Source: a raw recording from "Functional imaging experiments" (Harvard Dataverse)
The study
27 tethered Drosophila, each expressing GCaMP6s and tdTomato in one mushroom body output neuron type (MBON03, MBON04 or MBON22), were imaged by two-photon microscopy in five 5-min trials (alone, before, during, after-1h, after-2h). Flies were single-housed, group-housed, or single-housed and never given a second fly (inferred from file labels).

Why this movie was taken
It is one recording of many, not chosen for what it shows. This head-fixed adult female on an air-supported ball is from the never-given-a-second-fly set; this is epoch 4 of 5, alone, 1 h after epoch 3. Her first trial is the control. There is no timed stimulus and walking is not shown. Neurites of MBON04 (MBON-beta'2mp-bilateral) are in view. Three panels show one field: top, green, GCaMP6s (calcium); middle, GCaMP6s dF/F, black (0 or less) through purple and orange to pale yellow (4.5 or more), F0 being each pixel's 20th percentile, with dim pixels damped; bottom, magenta, tdTomato, a calcium-insensitive structural marker. Single plane, 0.311 µm/pixel, orientation unknown; 300 frames 1.00 s apart (0 to 300.6 s), each the mean of 8 raw frames. Aligned on tdTomato and smoothed; edges exposed by alignment are filled by reflection. Focal drift, deformation and bleaching are uncorrected, so changes shared with tdTomato may not be calcium. Contrast is set per movie. The authors excluded the first minute because laser onset appeared to affect fluorescence.

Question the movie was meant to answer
Does calcium in MBON04 neurites change over five minutes in a fly alone, and if so when, where, and independently of tdTomato?

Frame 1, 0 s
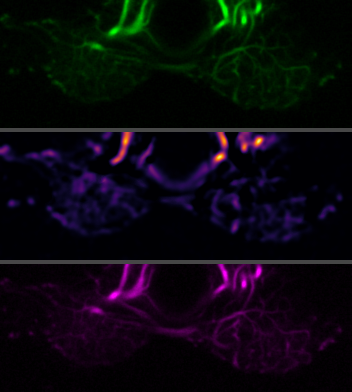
MBON04 is a mushroom body output neuron, typically glutamatergic in other work, whose dendrites read Kenyon cell activity in the β′2mp compartment while local dopamine adjusts those synapses. Its bilateral projections can carry that output to both hemispheres, and manipulations of glutamatergic β′2 output neurons bias flies toward or away from stimuli. Here its labelled neurites form two branched arbors flanking the midline, linked by crossing fibres and fed by thick tracts. I cannot tell dendrite from axon in this single plane.

When MBON04 depolarizes, calcium enters through voltage-gated channels and GCaMP6s brightens, while tdTomato reports only how much neurite lies in focus. With no partner and no timed cue, the recording probes spontaneous or internally driven activity.

The neurites begin above their own low baseline, but unevenly: dF/F is highest in some thick tracts, modest in the arc joining them across the midline, and weak and patchy in both arbors. The lower commissure, strong in tdTomato, shows little dF/F, so the signal does not simply follow neurite mass. Elevated calcium is possible, but laser onset, later bleaching or a different focal position could also raise this first frame above F0, and one frame cannot separate them.

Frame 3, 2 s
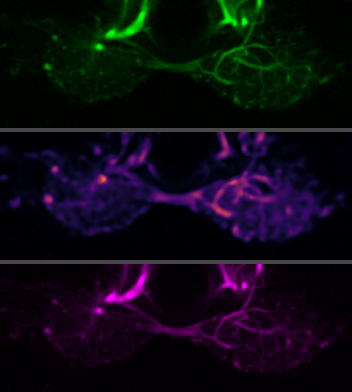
MBON04 probably gains calcium in both arbors and the looping branches as scanning begins, while the brain also moves through the focal plane. In the first second, when the view stays nearly the same, GCaMP6s rises about 17% in one arbor, 34% in the other and 50% in the loops, against 5 to 15% for tdTomato. Extra neurite in focus does not explain that difference. GCaMP6s can respond this fast to a burst of spikes, and shared excitation could spread along linked branches. In this fly's four other recordings, however, the arbors also brighten relative to tdTomato within two to three seconds of the start, so this is probably a response to the onset of scanning rather than spontaneous activity.

In the next second the tissue itself shifts. In both channels, one side's thick tracts rearrange, bead-like profiles appear in the adjoining arbor, and curved branches sharpen in the opposite arbor. The upper arc's fading and the new bright spots are therefore mostly focal. The commissure's climb then is largely shared too, 28% in GCaMP6s against 22% in tdTomato, so the arbors and loops are the better candidates for calcium. The thick tracts keep the same balance of the two markers throughout.

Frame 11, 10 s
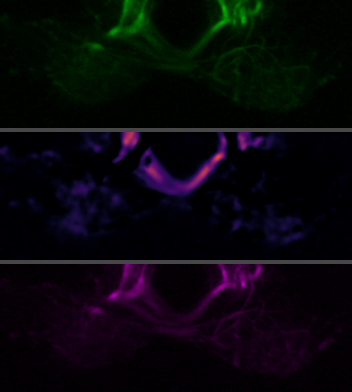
Between 9 and 10 s the brain moves abruptly through the focal plane, and the jump itself requires no change in MBON04 calcium. Until then GCaMP6s slips by 10 to 14% in both arbors from 2 to 9 s while tdTomato holds, and the loops and commissure change less, so a small calcium ebb may have begun in the finest branches. The branches otherwise only alternate between two slightly different views, in GCaMP6s and tdTomato alike.

At 10 s both markers dim across the commissure and arbors, the fine branches blur, and the arc joining the thick tracts across the midline comes into view in both. Its high dF/F therefore mostly reports a neurite entering focus, and the collapse elsewhere reports neurites leaving it. In tethered flies, leg, proboscis or abdominal movements can displace the brain this quickly; which, if any, acted here is not visible.

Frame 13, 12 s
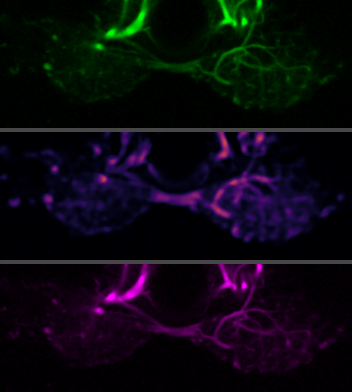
The brain springs back to nearly its earlier position within a second, so the 10 s episode was a brief displacement of the tissue, not a pulse of MBON04 activity. By 11 s the commissure, the looping branches of the more strongly lit arbor and the beaded rims of both arbors are sharp again in GCaMP6s and tdTomato together, while the arc across the midline drops out of both. A quick, reversible body movement that tugs on the brain would probably do this, though the fly's behaviour is not shown.

From 11 to 12 s the neurites hold nearly steady. A few bouton-like swellings at the edge of the dimmer arbor brighten, but tdTomato strengthens there too, so a small focal shift is the likelier cause. The commissure and looping branches still stand well above their F0. That could be sustained calcium, but a baseline set when they are out of focus or bleached would look the same.

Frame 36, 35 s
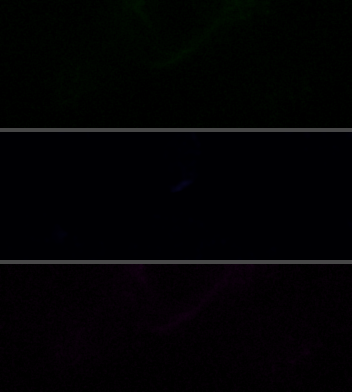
MBON04 calcium probably ebbs in the arbors, loops and commissure up to about 30 s, and at 35 s the brain has moved so far out of the focal plane that the neurites can no longer report it. The brain again alternates between two nearby planes, so only matching views are comparable. Between the matching views at 12 and 31 s, GCaMP6s falls 20 to 28% in both arbors, the loops and the commissure, while tdTomato falls only 6 to 9% and the thick tracts barely change. Most of the fall is over by 24 to 28 s. Uniform bleaching would dim the tracts as well. The same fly's other recordings show a similar ebb over the first half minute, so this is probably the response to scanning onset subsiding rather than spontaneous quieting.

Between 34 and 35 s both markers nearly vanish, leaving a faint, blurred arc across the midline; at 34 s the arc and the wavy branch appear together, probably because the brain moved within that second. As at 10 s, the arc points to displacement, now larger. The black dF/F therefore does not mean MBON04 fell silent.

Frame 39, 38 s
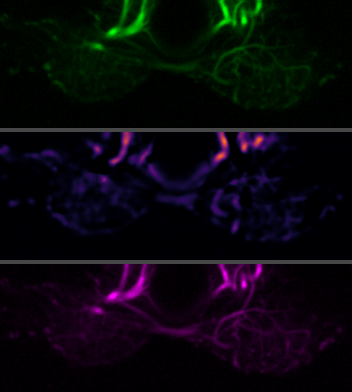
MBON04's neurites return to view as the brain slides back through the focal plane, so the blackout at 35 s was displacement rather than silencing. Both markers recover together by 36 s, first showing the arc across the midline, many separate profiles in the thick tracts, and blurred arbors. By 37 s the commissure and fine branches sharpen, and by 38 s the looping branches are clear while the arc fades. The arc therefore probably lies at a depth between the displaced position and the commissure. This return takes about three seconds, slower than the one at 11 s, as if a posture were relaxing, though the fly's behaviour is not shown.

The arc's dF/F peak at 36 s is probably inflated by a low F0, because it is seldom in focus. The brightest tract spots lose dF/F from 37 to 38 s, but as whole structures the tracts brighten in GCaMP6s and tdTomato by nearly the same amount, so the spots are probably profiles sliding out of focus rather than a fall in calcium. The commissure's dF/F is modest despite strong tdTomato, compatible with the earlier ebb but not proof of it.

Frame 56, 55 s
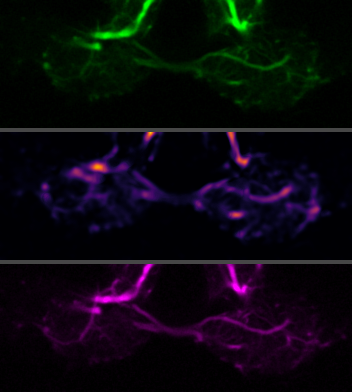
MBON04's arbors regain calcium slightly here before the brain shifts to a new depth. At 42 to 51 s the view closely matches that at 29 to 32 s, and GCaMP6s is 10 to 22% higher in both arbors and the loops while tdTomato is within about 4% and the thick tracts hardly change. Between 41 and 52 s the level is nearly steady, with a small further gain in the loops. This slow, shared recovery follows the early ebb and could be renewed weak excitation; bleaching cannot raise the signal. The commissure's dF/F falls when the arc returns at 44 s and recovers as the arc fades, so part of its modest value at 38 s was a plane effect.

By 55 s the brain has carried the neurites to a new level. A long, wavy branch then dominates one arbor in GCaMP6s and tdTomato, joined to the commissure, while the loops and many thick-tract profiles disappear. The tissue has probably moved opposite to the arc-revealing direction, placing the loops between arc and wavy branch in depth. The new dF/F hot spots, including a short segment below that branch, match tdTomato structures newly in focus, so low F0 probably inflates them.

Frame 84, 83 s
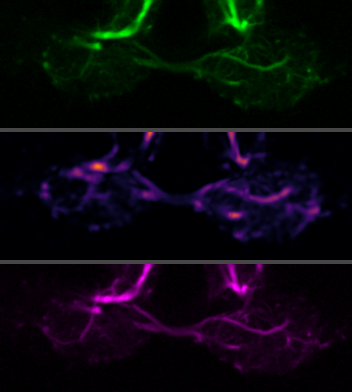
MBON04 probably shows a real, shared calcium rise that peaks near 76 s, set within constant travel of the brain through depth. Between matching views at 64 to 65 s and 76 s, GCaMP6s climbs 19 to 26% in both arbors and the loops, and 13 to 19% in the commissure, while tdTomato changes by 6% or less and the thick tracts hardly change. The rise builds from about 70 s and is fading by 83 s, when the arbors are 9 to 16% below their 74 s level. Arbors on both sides, loops and commissure change together, as weak depolarization shared by the neurons would predict. A small depth error should not lift all of them while tdTomato stays put.

Around it the movement continues. The brain goes past the wavy-branch level at 61 to 62 s, when the commissure fades and spots on both thick tracts and one arbor's rim peak, and swings back to the loops by 64 s. At 70 to 71 s it makes a brief excursion that reveals the arc in both markers. The hot spots follow this travel, which supports their being mostly focal. Whether that excursion and the calcium rise just after it are linked cannot be told from one case.

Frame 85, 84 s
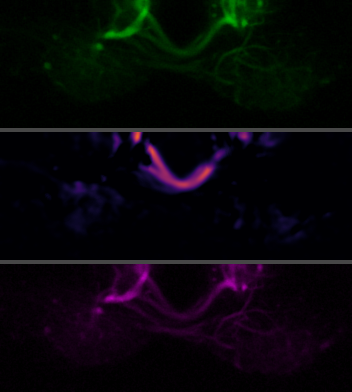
The brain jumps in depth within one second, so MBON04's sudden bright arc is probably neurite carried into focus rather than a calcium burst. GCaMP6s and tdTomato both reveal several parallel fibres joining the thick tracts across the midline, while the wavy branch and short hot spot vanish, the arbors blur and some curved loops reappear. This reverses the slower travel of 55 to 83 s and fits the depth order proposed earlier, with the loops between arc and wavy branch. A brief body movement could pull the brain this fast, but behaviour is not shown.

The commissure's near-zero dF/F does not show inhibition, because its fibres also dim and blur in tdTomato. The arc does outshine the commissure more in GCaMP6s than in tdTomato. Higher calcium in the arc is possible, but unequal indicator distribution could produce the same difference. The low F0 of a seldom-focused structure probably inflates its dF/F.

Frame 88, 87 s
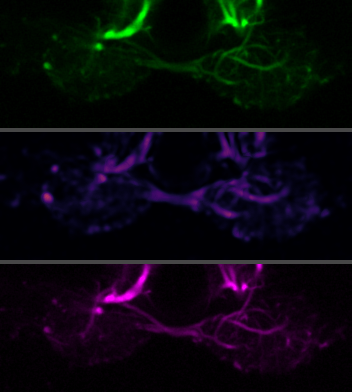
The brain rebounds within a second but settles at the looping-branch level rather than the wavy-branch level it held before the jump, so the bright arc at 84 s was probably a brief displacement, not an MBON04 burst. By 85 s the arc is nearly gone while the commissure, loops and arbor rims sharpen in GCaMP6s and tdTomato together, again consistent with loops lying between arc and wavy branch in depth.

A smaller rock at 86 s faintly restores the arc and raises dF/F in one thick tract; both subside by 87 s, and the tract's tdTomato profiles shift too, so this is probably focal.

The views at 85 and 87 s match closely. The brighter arbor, loops and commissure show no change beyond tdTomato, while the dimmer arbor gains about 9% in GCaMP6s with tdTomato flat, a marginal difference. The bouton-like swelling at that arbor's outer edge brightens more, but tdTomato there rises nearly as much, so most of its gain is focal. At 87 s the loops and brighter arbor are 13 to 16% lower in GCaMP6s than in a matching view at 77 s with no tdTomato change, so the earlier calcium rise has subsided.

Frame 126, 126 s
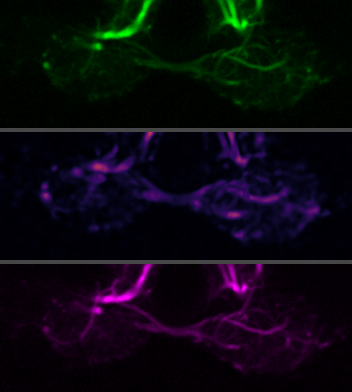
MBON04 calcium probably fluctuates modestly over these 39 s while its neurites drift between the looping-branch and wavy-branch levels. In matching views, GCaMP6s in both arbors rises about 9 to 14% from 93-98 s to 102-105 s and falls back by 107-110 s, with tdTomato within a few per cent. After that the sides differ: by 114 s the dimmer arbor gains over 20% while the brighter one gains only 2 to 6%, and by 119 s both stand 18 to 20% above their 107 s level. The thick tracts scarcely change. Input reaching one side before the other could do this, though residual movement could distort the lag. The similar dF/F at 93 and 107 s therefore hides a rise between them.

Most of the larger dF/F pattern still follows depth. When the mid-commissure fades, the bend of one thick tract, the opposite tract and the short segment below the loops brighten, as their tdTomato profiles rearrange. At 111 to 112 s both markers dim and the arc appears alongside the wavy branch, a brief displacement reversed by 113 s.

The bouton-like swelling varies with plane, but from 107 to 114 s it brightens 31% against 6% in tdTomato, so it probably shares in the dimmer arbor's rise.

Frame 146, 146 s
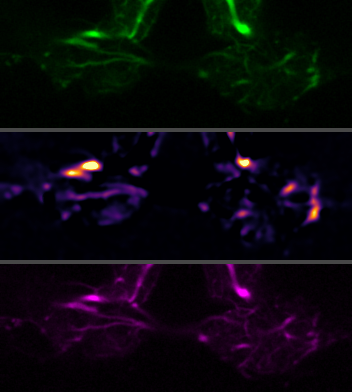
MBON04 calcium probably begins a lasting decline here, while the brain makes two excursions past the wavy-branch level, the second carrying its neurites furthest. Between matching views at 121 to 122 s and 136 s, GCaMP6s falls 14 to 20% in both arbors and the loops, with tdTomato within about 5%. From 134 to 142 s, at a deeper matching level, it slips a further 6 to 8% with tdTomato steady. The thick tracts keep the same balance of the two markers, so uniform bleaching is a poor explanation; weakening excitation shared by the neurons fits better.

The travel itself explains the bright spots. By 129 s the commissure blurs and fresh profiles appear in the thick tracts and both arbors. The neurites are back near their 126 s view at 136 s, pass an intermediate level at 139 s and return to the new one by 143 s. At 146 s the commissure is almost gone from both markers and the wavy branch is broken into pieces. The brightest dF/F spots, in paired tract segments, the opposite tract's swollen end and one arbor's outer rim, appear on both visits at similar strength, as expected if low F0 inflates structures seldom in focus. Their steadiness does not speak for the fine arbors, which are dimming.

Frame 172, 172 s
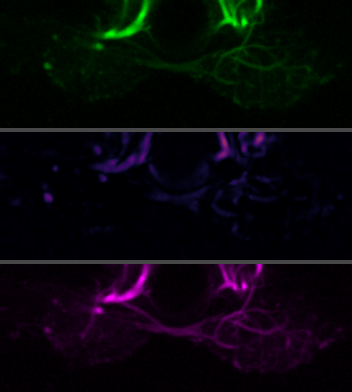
MBON04 calcium probably keeps declining slowly while the brain rests at its furthest level. From 146 to 168 s tdTomato shows nearly the same branches, yet GCaMP6s falls by roughly 5 to 15% across both arbors, the loops and the long arbor branch, while tdTomato there slips by at most about 4%. The bright tract segments and the outer rim dim more nearly in step with tdTomato. The change is too gradual to stand out between neighbouring moments, and it looks like fading excitation rather than a discrete event. A brief shift at 156 to 157 s brings the wavy branch and commissure back into both markers and dims the hot spots; it has largely reversed by 160 s, so it is focal.

Between 170 and 172 s the brain travels back to the looping-branch level, with a trace of the arc. The commissure and loops are clear in tdTomato, yet their dF/F is low. Just afterwards, near 173 s, GCaMP6s is about 22 to 35% lower in both arbors, loops and commissure than in matching views at 101 to 117 s, against 1 to 10% for tdTomato. Lower calcium is therefore the likelier reading, because the thick tracts fall by no more than 10%. A bouton-like swelling on the dimmer arbor's outer edge stands out more in GCaMP6s than in tdTomato, but uneven indicator could do this.

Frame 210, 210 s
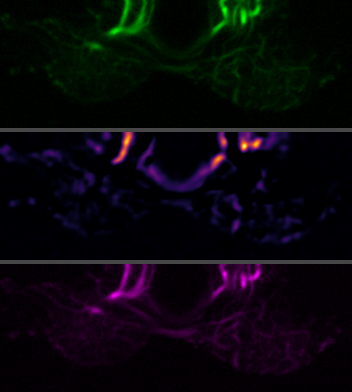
The brain is thrown far through the focal plane here, twice blanking MBON04's neurites, before calcium probably rises again near 210 s. At 172, 178 and 191 s the looping-branch views nearly match and GCaMP6s stays low in the commissure, loops and arbors, so the decline was lasting rather than a momentary dip. At 180 and again at 183 s both markers vanish almost completely. The arc appears between and after these losses, and the loops return by about 188 s. At 207 s both markers fall to about a quarter of normal, and at 208 s only the arc and tract fibres are clear. These events resemble the blackout at 35 s. Repeated body movements could pull the brain this way, but behaviour is not shown.

At 210 s the brain is sliding back from that last displacement: tracts split into separate fibres, loops are broken up, and the arc is fading from its peak a second earlier. Arc signal scales with displacement in both markers. In a similar view at 202 s, however, GCaMP6s in both arbors and the loops was 14 to 24% lower relative to 210 s, with tdTomato within 3%. A shared calcium rise following the displacement is possible, and because the signal recovers, bleaching cannot be the whole cause of the earlier low level.

The bouton-like swelling weakens at 204 s and is lost by 210 s, so it follows depth.

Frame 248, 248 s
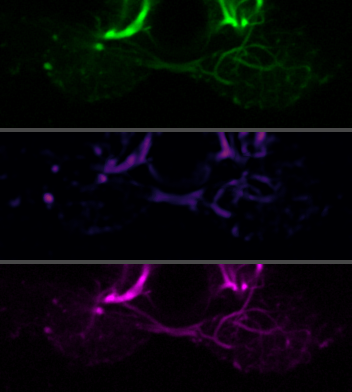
MBON04 probably has a clear, shared calcium rise at about 230 to 236 s. Between matching views at 222-223 s and 231-233 s, GCaMP6s rises 14 to 34% in both arbors and the loops and 10 to 18% in the commissure, while tdTomato there changes by 4% or less and the thick tracts stay level. By 238 to 239 s it has fallen 17 to 22% again at matching depth. Some seven to eight seconds, on both sides at once, suits a bout of weak depolarization shared by the neurons better than a depth error or bleaching. A smaller gain follows at 240 to 243 s.

The higher level seen at 210 to 214 s has also subsided by 216 s, when the looping-branch view returns and the arbors match their 188 s level. As the brain moves back, the arc fades to a trace, the tract hot spots shrink, and the commissure and loops sharpen in both markers. Brief displacements interrupt this: at 219 to 220 s, and again near 236 s, the arc reappears while the arbors blur in both markers, and each reverses within about two seconds. At 242 s the loops and tracts rearrange toward the wavy-branch view.

The bouton-like swelling returns with this depth and stays brighter in GCaMP6s than in tdTomato, which favours uneven indicator or steady local calcium.

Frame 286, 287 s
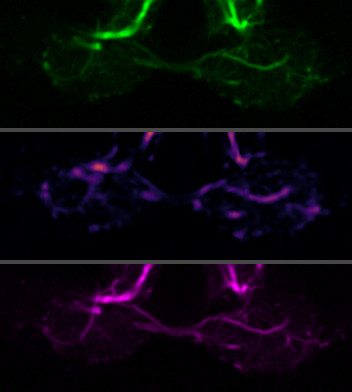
MBON04 calcium probably falls and then rises sharply in both arbors here, the largest rise since the early response to scanning. The brain still rocks between looping-branch and wavy-branch levels, but tdTomato shows closely matching branches in several pairs of views. From 248 to 273 s and from 254 to 280 s, GCaMP6s drops 15 to 23% in the commissure, loops and fine arbors, while tdTomato changes by 10% or less and the thick tracts change little. It then climbs between about 280 and 283 s. At 284 to 285 s both arbors and the loops stand 35 to 45% above matching views at 274 to 276 s, with tdTomato within 6%, and at 287 s they remain raised by 27 to 33% over 267 s.

Bleaching could explain the decline but not the recovery. An onset within about three seconds, on both sides and in the wavy branch and loops too, is what coordinated depolarization or shared input would produce, with GCaMP6s rising at its usual pace. The commissure follows less strongly and the thick tracts scarcely take part. The plane moves from loops toward the wavy branch during the rise, so its exact shape is less certain than its size. The brightest tract and short-segment spots were already present at this level and are still probably inflated by low F0.

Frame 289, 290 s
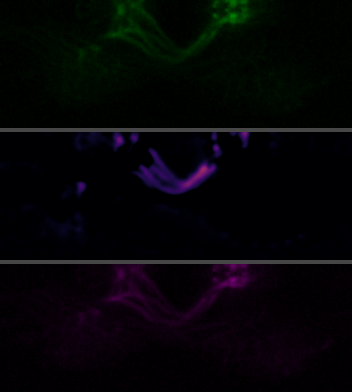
MBON04's neurites are swept through depth by a fast brain movement, so the sudden loss of arbor signal is probably displacement rather than silencing. At 288 s the view almost matches 287 s, and dF/F stays raised in the fine branches of both arbors. The rise I flagged was therefore not a single-frame flicker, though the wavy branch and brightest tract spot dim slightly and the commissure gains a little, as a small depth shift could cause.

By 289 s the loops replace the wavy branch and a faint arc appears. By 290 s the arc's parallel fibres dominate, while commissure and arbors nearly vanish from GCaMP6s and tdTomato alike. This passage from wavy branch through loops to arc within about two seconds strongly supports the depth order proposed earlier. A body movement could pull the brain this way, but behaviour is not shown. The arc's dF/F is probably inflated by low F0, and the displacement hides how any calcium rise in the arbors ends.

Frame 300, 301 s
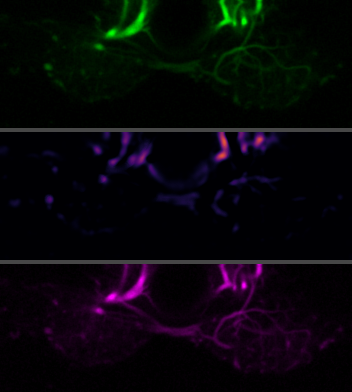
MBON04 calcium is still raised in both arbors after the jump but is already fading, and by the end it has largely subsided. By 292 s the brain has returned to the looping-branch level. Compared with matching views at 274 to 280 s, before the rise, GCaMP6s is then 33 to 44% higher in the dimmer arbor and 20 to 29% higher in the other, with tdTomato within about 4%. Compared with 284 to 288 s, the brighter arbor has lost 17 to 19% by 295 to 298 s and the dimmer one 6 to 13%, so the two sides decay at different rates.

The view at 301 s nearly matches 292 s in tdTomato, yet GCaMP6s has fallen a further 19% in the dimmer arbor, and 12 to 13% in the other and its loops. The commissure and the brightest tract spot change little. Nine seconds is short for bleaching, and excitation ending while calcium is cleared could produce this ebb, although a small depth error remains possible. From 294 to 297 s the arbors rest at a nearly steady level before the final fall. Over the five minutes most striking dF/F patterns follow depth, but this rise of some fifteen to twenty seconds, with tdTomato unchanged, is the strongest of several shared calcium candidates after the scanning onset; it is still not proof.

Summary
MBON04 carries β′2mp mushroom body output to both hemispheres. In other work each neuron has sparse dendrites in β′2mp and dense axons on both sides (PMC4273437), so many of these branches may be axonal, though this plane does not show it. Here the labelled neurites form two arbors joined by a commissure, thick tracts and an arc across the midline.

Two things happen at once. The brain moves through depth, which makes most of the striking dF/F patterns. Fast displacements expose the arc at 10, 70-71, 84, 111-112, 219-220, 236 and 290 s, and larger ones nearly erase both markers at 35, 180, 183 and 207-208 s. Slower travel takes the neurites furthest at about 140-171 s.

Beneath this, GCaMP6s in both arbors, the loops, wavy branch and commissure rises and falls together when views with matching tdTomato are compared. It jumps in the first two seconds and ebbs by about 30 s, recovers slightly by 50 s, peaks near 76 s, fluctuates at 100-124 s, declines to a low by 172-206 s, is higher at 210-214 s and 230-236 s, falls to about 280 s, climbs within three seconds by 283 s, and is low again by 301 s. The thick tracts and arc stay nearly flat relative to tdTomato.

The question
Probably yes: GCaMP6s changes independently of tdTomato, in the arbors and commissure of both sides. After the first minute the clearest rises are near 76 s (19-26% in the arbors), 231-233 s (14-34%) and 281-285 s (35-45%), each with tdTomato within about 6%. Between well-matched views the arbor ratio varies by about 16%, against 2-3% for the thick tracts and for one tdTomato region against another. The decline from about 120 to 173 s is real relative to tdTomato, and the later recoveries show it was not only bleaching.

The early rise and ebb appear at the start of all five recordings of this fly, so they probably belong to scanning onset and do not count as spontaneous activity. The arc's brightness, the blackouts and the hottest dF/F spots are mostly depth effects, with F0 lowered by absence from focus. A single drifting plane still limits timing and size, and events during displacements are hidden. Nothing here says what drove the changes.

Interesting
1. Arbors and commissure fluctuate together while thick tracts and the arc hardly change. Thin branches with synapses may admit more calcium, or the tracts may be primary neurites or fibres with few calcium channels. Confidence: high for the difference in GCaMP6s relative to tdTomato, low for its cause. Test with fast volumetric ratio imaging, voltage imaging and a presynaptic marker.

2. Rim swellings on the dimmer arbor, most of all one bouton-like swelling, are brighter in GCaMP6s relative to tdTomato than the arbor around them. They could hold steadily higher calcium, perhaps presynaptic, or contain more indicator. Confidence: high for the mismatch, low for its cause. Test with a presynaptic marker, calcium-insensitive GFP and blockade of calcium channels.

3. Several displacements, at 70-71, 111-112 and 207 s, are followed within seconds by higher arbor calcium, but others, at 84, 219 and 290 s, are not, and the largest rise at 281 s began without one. Movement may accompany MBON04 activity, but across all displacements the link is not established. Confidence: low. Test with synchronized video of legs, proboscis and abdomen during volumetric imaging.

4. Scanning onset seems to excite MBON04 for about half a minute in every recording of this fly. Light seen by the eyes or heating could do it. Confidence: moderate to high for the response, low for its route. Test with blinded flies and different laser powers.

